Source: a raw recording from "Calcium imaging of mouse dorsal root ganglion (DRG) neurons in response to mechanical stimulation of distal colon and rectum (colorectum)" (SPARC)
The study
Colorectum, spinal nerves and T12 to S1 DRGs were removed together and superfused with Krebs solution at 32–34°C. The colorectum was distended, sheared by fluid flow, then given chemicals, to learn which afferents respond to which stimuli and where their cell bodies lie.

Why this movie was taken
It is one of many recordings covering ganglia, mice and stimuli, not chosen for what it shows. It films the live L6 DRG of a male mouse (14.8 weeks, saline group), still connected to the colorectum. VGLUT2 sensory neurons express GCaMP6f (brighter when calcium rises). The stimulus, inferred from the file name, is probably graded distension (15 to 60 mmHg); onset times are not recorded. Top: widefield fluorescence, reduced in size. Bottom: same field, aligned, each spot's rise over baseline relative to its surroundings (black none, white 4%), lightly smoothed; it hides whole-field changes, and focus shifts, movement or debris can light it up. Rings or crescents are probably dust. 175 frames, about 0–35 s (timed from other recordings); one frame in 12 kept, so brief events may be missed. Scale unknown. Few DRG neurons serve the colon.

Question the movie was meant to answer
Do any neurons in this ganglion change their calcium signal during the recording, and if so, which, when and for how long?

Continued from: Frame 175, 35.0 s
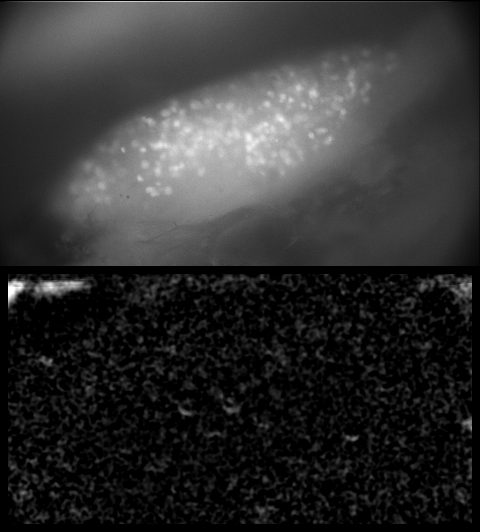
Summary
L6 DRG somata report activity in their distant peripheral endings. Gut stretch opens mechanosensitive channels in colonic afferents, and spikes reaching the soma admit calcium and brighten GCaMP6f. Here the ganglion was pulled from rest four times, at about 3.5–8.2, 10.2–15.0, 16.6–21.4 and 23.0–28.1 s. Onsets were about 6.5 s apart, and the displacement was about half a soma's width in the first two bouts and grew to about one and a half in the last. Published recordings of this kind used 5-s steps of 15, 30, 45 and 60 mmHg (PMC6513768), and another ganglion's distension recording moves on a similar schedule. These were therefore probably the four distension steps.

One blurred, compact source at the tapered end brightened in every step, by about 1.4, 1.3, 1.9 and 3.7% over its surroundings, and faded after each release. Small specks beside it grew with the displacement as that end tilted into focus. Resolved VGLUT2-lineage somata otherwise kept their relative brightness.

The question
Probably yes, for one source. The blurred patch at the tapered end is probably an out-of-focus stretch-sensitive afferent, or a few of them, active during each of the four holds. Three observations favour calcium over movement. In the second hold it declined while displacement and sharpness did not. After the third and fourth releases it lagged the recoil by a few tenths of a second. In a shear-flow recording of the same ganglion it brightened for several seconds with the tissue still and the specks unchanged. Against this, its size largely follows displacement, so focus probably contributes and the amplitudes are not reliable measures of firing.

No resolved soma responds convincingly; responding somata in another L6 ganglion rise by about 6–15%. The specks are best explained by tilt: the tapered end sharpens by about 10% in the fourth step while the middle softens. A faint upper-margin patch of about 0.7%, present only from the third release onward, is unexplained. Deep or brief responses could be missed, and pressure was not recorded with the movie.

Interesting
1. The tissue itself seems to record the stimulus: four evenly timed holds of about 5 s that grow overall. Confidence that they are distension steps is fairly high. A synchronised pressure trace, and a run with the colorectum disconnected, would confirm it.

2. The tapered-end source brightens in all four distension steps and also with shear flow. If it is one neuron, this matches the muscular-mucosal class described in mouse L6 (PMC6513768). Confidence is moderate, because overlapping cells or focus could imitate it. Refocusing on that end, with a calcium-insensitive reference fluorophore, would settle it, as would testing whether the rise survives block of nerve conduction.

3. Most visible neurons ignored distension, as expected when about 3% of VGLUT2 neurons innervate the colorectum (PMC6513768), and tugging the ganglion did not visibly excite them. Confidence is moderate, because viability was not shown. Retrograde labelling from the colon, followed by nerve stimulation or high potassium, would identify colonic cells and confirm that they can respond.

